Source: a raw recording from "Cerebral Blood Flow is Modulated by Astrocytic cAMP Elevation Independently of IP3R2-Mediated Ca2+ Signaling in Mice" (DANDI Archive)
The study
The authors ask whether a rise in cAMP in mouse cortical astrocytes, which wrap the brain's blood vessels, changes vessel diameter, and whether this needs calcium release through the IP3 receptor type 2. Blue light drives a cAMP-making enzyme (bPAC) in astrocytes; control mice, IP3R2 knockouts, startle and whisker stimulation serve as comparisons.

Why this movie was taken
It is one of many recordings, not chosen for what it shows, and may be uneventful. A control-group female C57BL/6j mouse, 12 weeks old, under ketamine-xylazine, received 2 min of whisker stimulation; its start time is not stored. Somatosensory cortex is seen from above with a one-photon macroscope. Albumin-mScarlet labels plasma, so surface vessels are bright. Left: fluorescence. Right: smoothed change from the first 20 s (mid-grey none, white brighter, black dimmer, ±5%). Bright lines on both walls mean widening, dark lines narrowing; one of each means movement. Slow, even brightening of all vessels can come from background bleaching. The clip runs 0 to 318 s in 160 frames, each averaging 10 raw frames (5 per s), which hides fast changes. Small sideways shifts were corrected and broad brightness changes divided out. Scale not recorded.

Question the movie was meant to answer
Does the width of surface vessels change during a recording with prolonged whisker stimulation, and if so, in which vessels, when and in which direction?

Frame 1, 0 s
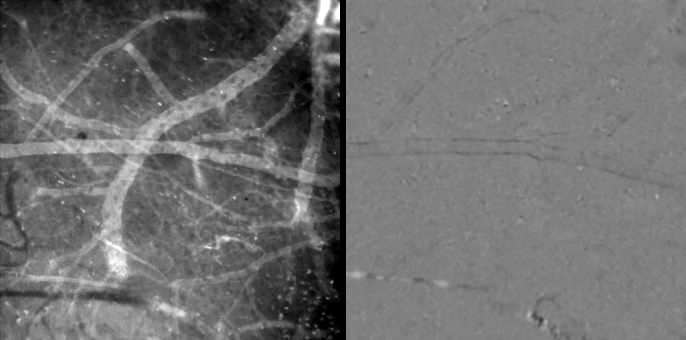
Pial arteries and veins lie on the surface of the somatosensory cortex here, their plasma filled with albumin-mScarlet. Arteries are wrapped in ring-like smooth muscle that sets their diameter and so the blood supply to the tissue below; veins have little of it and drain blood more passively. Active neurons, with astrocyte endfeet and endothelium contributing, normally relax arterial muscle within seconds of whisker stimulation. This recording asks whether two minutes of stimulation widens, narrows or leaves unchanged these vessels in a control mouse.

The even, smooth-edged trunk running across the field is probably an artery, and the wide, mottled vessel it crosses is probably a vein, where aggregating red cells exclude the dye. The trunk and its branches already carry dark lines on both walls, and the slender arching vessel on the other side of the vein does so faintly, so both begin slightly narrower than their own 20 s average. The putative vein shows no paired lines. Arterial muscle is therefore probably in the contracted part of a slow spontaneous oscillation (vasomotion), which is common under anaesthesia, rather than showing a response: the stimulus time is unknown, and one frame cannot separate an oscillation from a drift.

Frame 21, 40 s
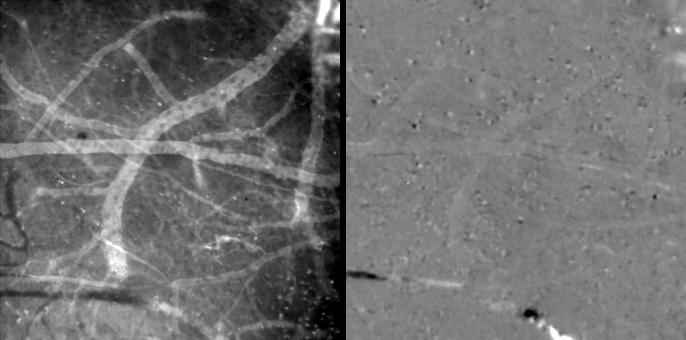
The arterial muscle is cycling between contraction and relaxation, which supports vasomotion over a one-way drift. The trunk's initial narrowing fades by 6 s and gives way to faint bright lines on both walls at 14 s, so it briefly widens. It then narrows again from about 26 s, most strongly at 34 s, when its branches and the slender arching vessel narrow too. That shared timing suggests the arching vessel is also an artery, with muscle coupled through gap junctions or driven by a common pressure signal. By 40 s most of this narrowing has relaxed; the downstream trunk shows mainly one bright line, so widening there is uncertain.

The putative vein brightens faintly without wall lines, which fits background bleaching rather than dilation. Along the vessel near the lower edge, patches change in place, probably red-cell and plasma segments in slow flow. No sustained stimulus response is evident.

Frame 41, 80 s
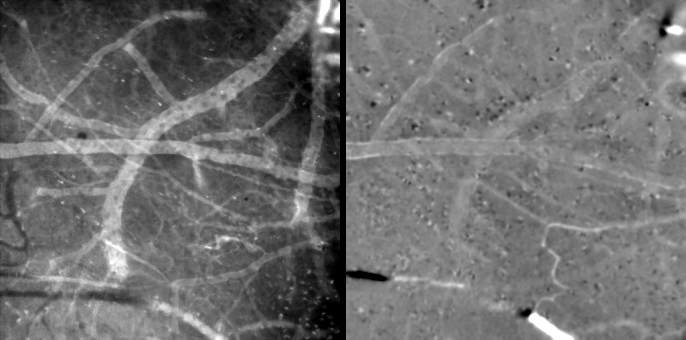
The arterial muscle relaxes abruptly, in the first change that stands out from its spontaneous cycling. The trunk is still 1 to 3% narrow at 54 to 64 s, then widens from 66 s to a peak at 70 to 74 s, about 6 to 9% above its width just before, with bright lines on both walls. The arching vessel, which joins the trunk upstream, widens by 7 to 12% at the same moment, so one arterial tree relaxes together. This is faster than any earlier swing and is probably the whisker response, with stimulation starting near 65 s: arteries in another recording of this mouse, under the same protocol, widen at the same 66 s, which free-running vasomotion would not do. In anaesthetised rats, forepaw stimulation widens pial arteries by 7% with a peak at 3 s, and blocking gap junctions cuts this to 3.2% (PMC6286957). By 80 s the widening has partly subsided, more downstream than upstream.

The putative vein shows no such jump. A thin winding vessel joined to the one at the lower edge brightens faintly at 54 to 60 s, fades, then brightens strongly along its whole path at 80 s. Red-cell-poor plasma is probably entering it intermittently from the persistently bright segment, though widening of so thin a vessel cannot be excluded.

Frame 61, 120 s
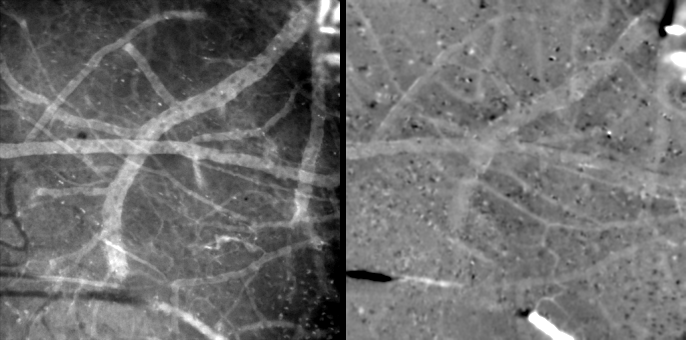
The arterial muscle regains tone in two stages after its abrupt relaxation: the first peak is lost quickly, then a smaller dilation declines slowly. At 80 to 96 s the upstream trunk is still about 4% wider and the arching vessel 3 to 8% wider than at 40 to 64 s, but the downstream trunk only about 2%. By 120 s upstream widening has shrunk to 1 or 2% and the downstream trunk is back at, or just below, its earlier width. An early peak followed by a lower level is the usual course of arterial responses to sustained sensory stimulation under anaesthesia (PMC9780254), so this fits whisker stimulation that is still running, though nothing here shows the stimulus itself.

Downstream, the trunk develops a dark line along one wall from about 100 s. That wall moves inward while the opposite wall hardly moves, so tone is probably rising there, with at most a slight sideways shift.

The putative vein widens gradually by only about 1% between 66 and 100 s, without the arterial jump. Passive filling by the extra inflow would explain this, but so small a change is uncertain. All vessels also brighten slowly, as expected from background bleaching. The thin winding vessel dims from its 80 s peak to about half that brightness, which favours a pulse of red-cell-poor plasma over lasting widening.

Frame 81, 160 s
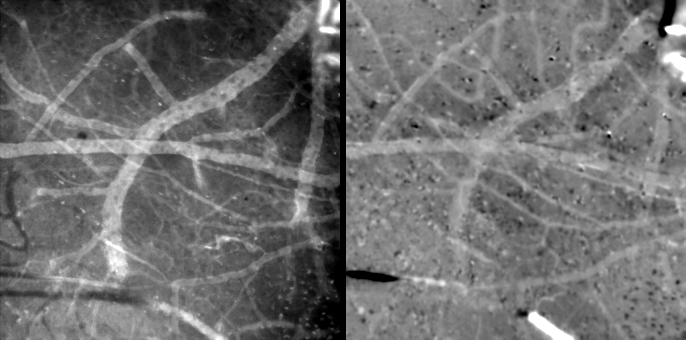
The arterial muscle has given up most of its dilation but keeps cycling. At about 138 to 142 s the trunk, its branch and the arching vessel all narrow by roughly 1 to 4% and then widen back by 154 to 160 s, so this is a shared swing of tone. It shows best as a dark line along one side of the downstream trunk and of the branch leaving it just past the vein crossing, where one wall moves inward and the opposite wall stays nearly still; a slight shift may add to it, but displacement alone would move both walls. Across these swings the upstream trunk averages about its width at 40 to 64 s and the downstream trunk is slightly narrower. If stimulation began near 65 s it should still be running, so its vascular effect has either weakened or is hidden by slowly rising tone.

The thin winding vessel and the fine vessel feeding into its path brighten at 126 s and more sharply at 140 s, then fade. This repeat supports intermittent filling with red-cell-poor plasma, probably as flow is redistributed among small branches.

The putative vein and most other vessels brighten gradually and evenly, still best explained by background bleaching.

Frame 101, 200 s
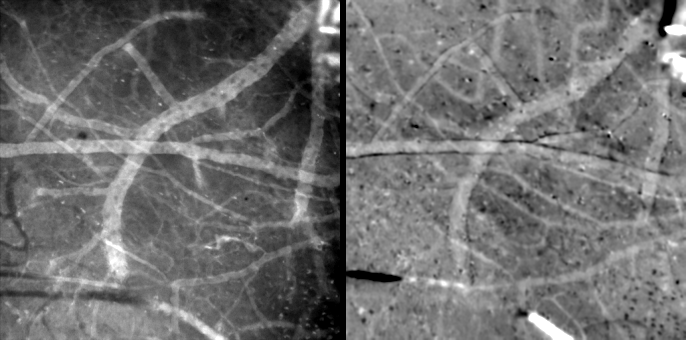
The arterial muscle contracts abruptly, giving the strongest narrowing so far. The trunk narrows modestly at 162 to 168 s, partly recovers, then narrows by another 4 to 5% between 186 and 190 s, with dark lines on both walls near the vein crossing. The branch just past the crossing narrows by about 4% and the arching vessel by about 5% at the same moment, so the whole arterial tree shares it. The step comes 120 s after the abrupt widening at 66 s, which is the stated length of the stimulation, and another recording of this mouse also narrows at about 186 s. The whisker stimulation therefore probably ended near 185 s. Some dilation may have persisted until then beneath slowly rising tone; an active constriction may also follow, like the post-stimulus undershoot in blood volume that depends on type-I nNOS interneurons in mice (PMC11785022).

Along much of the trunk one wall moves far more than the other. The width still falls, so this is constriction with at most a slight shift of the vessel.

The putative vein makes no comparable step, changing by about 1% or less. The thin winding vessel brightens to a peak at 180 s, dims by 186 s and is faint at 192 s, another brief pulse consistent with intermittent plasma filling.

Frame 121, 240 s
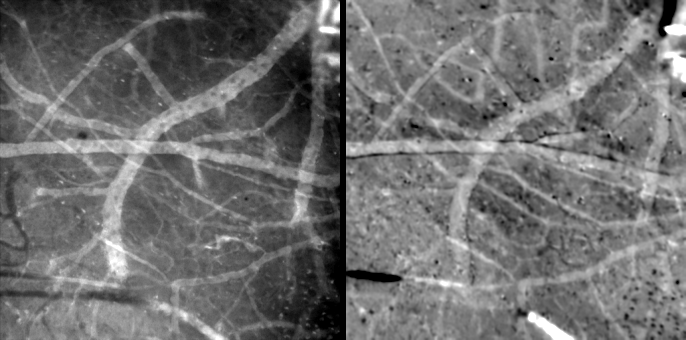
The arterial muscle stays constricted after the step at 186 s, with vasomotion riding on the raised tone. Averaged over the trunk, its branches and the arching vessel, width recovers to about 4% below its 0 to 20 s level at 206 s, falls to about 8% below at 212 s, recovers briefly to 3% below at 218 s, then stays 7 to 8% below from 222 to 232 s and eases slightly by 240 s. Both walls are dark near the vein crossing; downstream mainly one wall moves inward, which still narrows the vessel. Loss of dilating signals after stimulation probably began this narrowing, but its persistence suggests that resting tone has also risen since the start, for example as anaesthesia or blood pressure drifts.

The putative vein makes no abrupt change. Its lower stretch has become about 4% and its upper stretch about 2% narrower very gradually, so a small part of the slow arterial change could be passive or come from focus.

The thin winding vessel brightens along its path to the lower vessel at 216 to 220 s, begins to dim by 226 s and is faint by 234 s. This is another brief pulse of red-cell-poor plasma. The fine vessels beside the vein brighten slowly, as expected from background bleaching.

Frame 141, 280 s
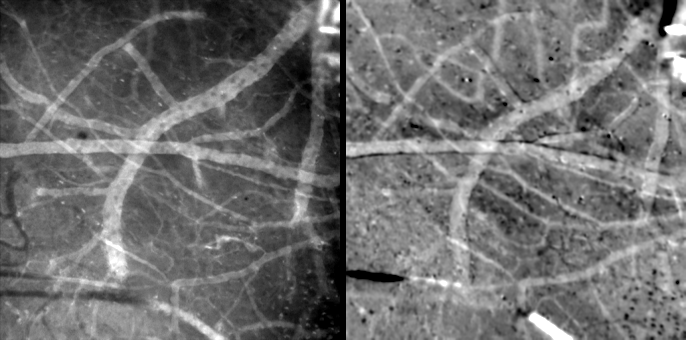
The arterial muscle holds its raised tone on a plateau, neither relaxing back to its starting width nor clearly contracting further. The trunk stays about 5 to 9% narrower than in the first 20 s from 240 to 280 s, with only small fluctuations, and the branch just past the crossing stays 8 to 10% narrower; the arching vessel is narrowed less, by about 4%. The dark line along the branch is mostly one-sided because one wall has moved in much further than the other, which is narrowing with perhaps a slight shift. The narrowing began abruptly at about the time stimulation probably ended, so loss of the whisker-driven dilation explains its onset. A plateau lasting well over a minute is harder to explain that way, and a slow rise in tone from a change in anaesthetic depth or blood pressure probably contributes.

The putative vein still shows no abrupt or convincing paired narrowing. The thin winding vessel brightens modestly from about 254 s and stays near that level, flickering, until about 270 s before dimming slightly by 280 s, so this filling lasts longer than the earlier pulses but is weaker.

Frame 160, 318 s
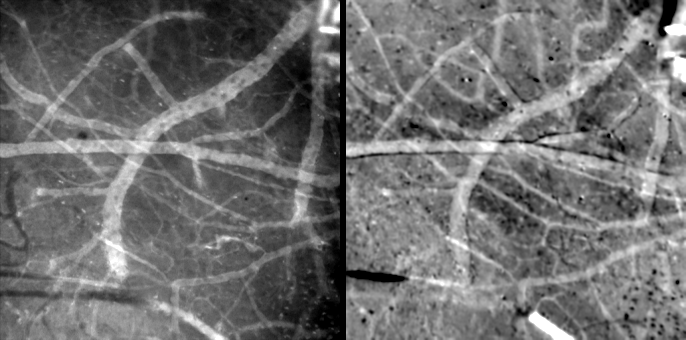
The arterial muscle keeps its raised tone to the end, with no return to the starting width. At 300 to 318 s the trunk is about 6 to 11% narrower than in the first 20 s, the branch just past the crossing about 11% and the arching vessel about 5%, with small shared fluctuations that suggest weak vasomotion riding on the plateau. The offshoot running from beside the arching vessel to the vein has a dark edge, but both its walls have drifted the same way and it has not narrowed, so it has slightly moved and is probably a venous tributary. The putative vein brightens like the artery; it has made no abrupt change, although its lower stretch has slowly become 4 to 5% narrower, so a passive or focus contribution to the slowest arterial change remains possible.

Over the recording, arteries cycled weakly, widened abruptly at 66 s, lost most of that widening over the next minute, then narrowed abruptly at 186 s and stayed narrow. The 120 s between these steps matches the stimulation period, so a whisker response is the best explanation of both, while drifting anaesthesia or blood pressure may account for the narrowing that persists beyond it.

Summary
Surface arteries set cortical blood supply through ring-like smooth muscle; veins drain it more passively. Here the putative artery, a trunk crossing the putative vein, and the arching vessel that joins it first cycled together by a few per cent, as in vasomotion. At 66 s they widened abruptly, reaching 5 to 12% above their width just before by 70 to 74 s. The peak was lost quickly; a smaller dilation, larger upstream, declined until about 120 s, and a shared narrowing passed at about 140 s. At 186 s all arterial segments narrowed abruptly by another 4 to 5%, and they ended about 5 to 11% narrower than at the start. The putative vein made neither step. Vessels brightened slowly, probably mainly from background bleaching, while a thin winding vessel filled intermittently. Neuronal and astrocyte activity were not recorded, so the movie shows the arteries' behaviour without identifying the signal driving it.

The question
Yes, probably. The trunk, its branches and the arching vessel widened at 66 s and narrowed at 186 s. The stimulus time is not stored, but the two steps are 120 s apart, the length of the stimulation, and another recording of the same mouse has steps at the same times; a recording from another mouse shows a weaker version and two more show no clear pair of width steps. Stimulation therefore probably ran from about 65 to 185 s, evoking an early peak, a smaller declining dilation and a narrowing at its end. In anaesthetised animals a peak followed by a plateau is usual (PMC9780254). How much of the later narrowing is a post-stimulus constriction, and how much a slow rise in tone from drifting anaesthesia or blood pressure, cannot be told. Downstream, mainly one wall moves inward, but width falls, so displacement alone does not explain it. The vein widened by about 1% between 66 and 100 s and later narrowed gradually by about 2 to 5%; these changes are small and may include focus or brightness effects.

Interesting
1. The dilation faded while stimulation was probably still running, and was held longer upstream and in the arching vessel than downstream. Neuronal adaptation under anaesthesia or a local return of tone could explain this. Moderately sure of the time course, unsure of the cause; recording neuronal calcium and a stimulus trigger alongside diameter, and repeating this awake, would test it.

2. The thin winding vessel brightens in repeated pulses (for example 80, 140, 180 and 220 s). Red-cell-poor plasma may be entering it intermittently as flow shifts between small branches. Moderately sure; labelling red cells and line-scanning its flow with two-photon microscopy would test this.

3. The lower-edge vessel has a lasting dim segment and, from about 60 s, a lengthened bright segment. Red cells and plasma may have separated in slow or stalled flow, perhaps in a dural or injured vessel. Moderately sure about separation, unsure of the cause; red-cell tracking, depth imaging and unfiltered frames would help.

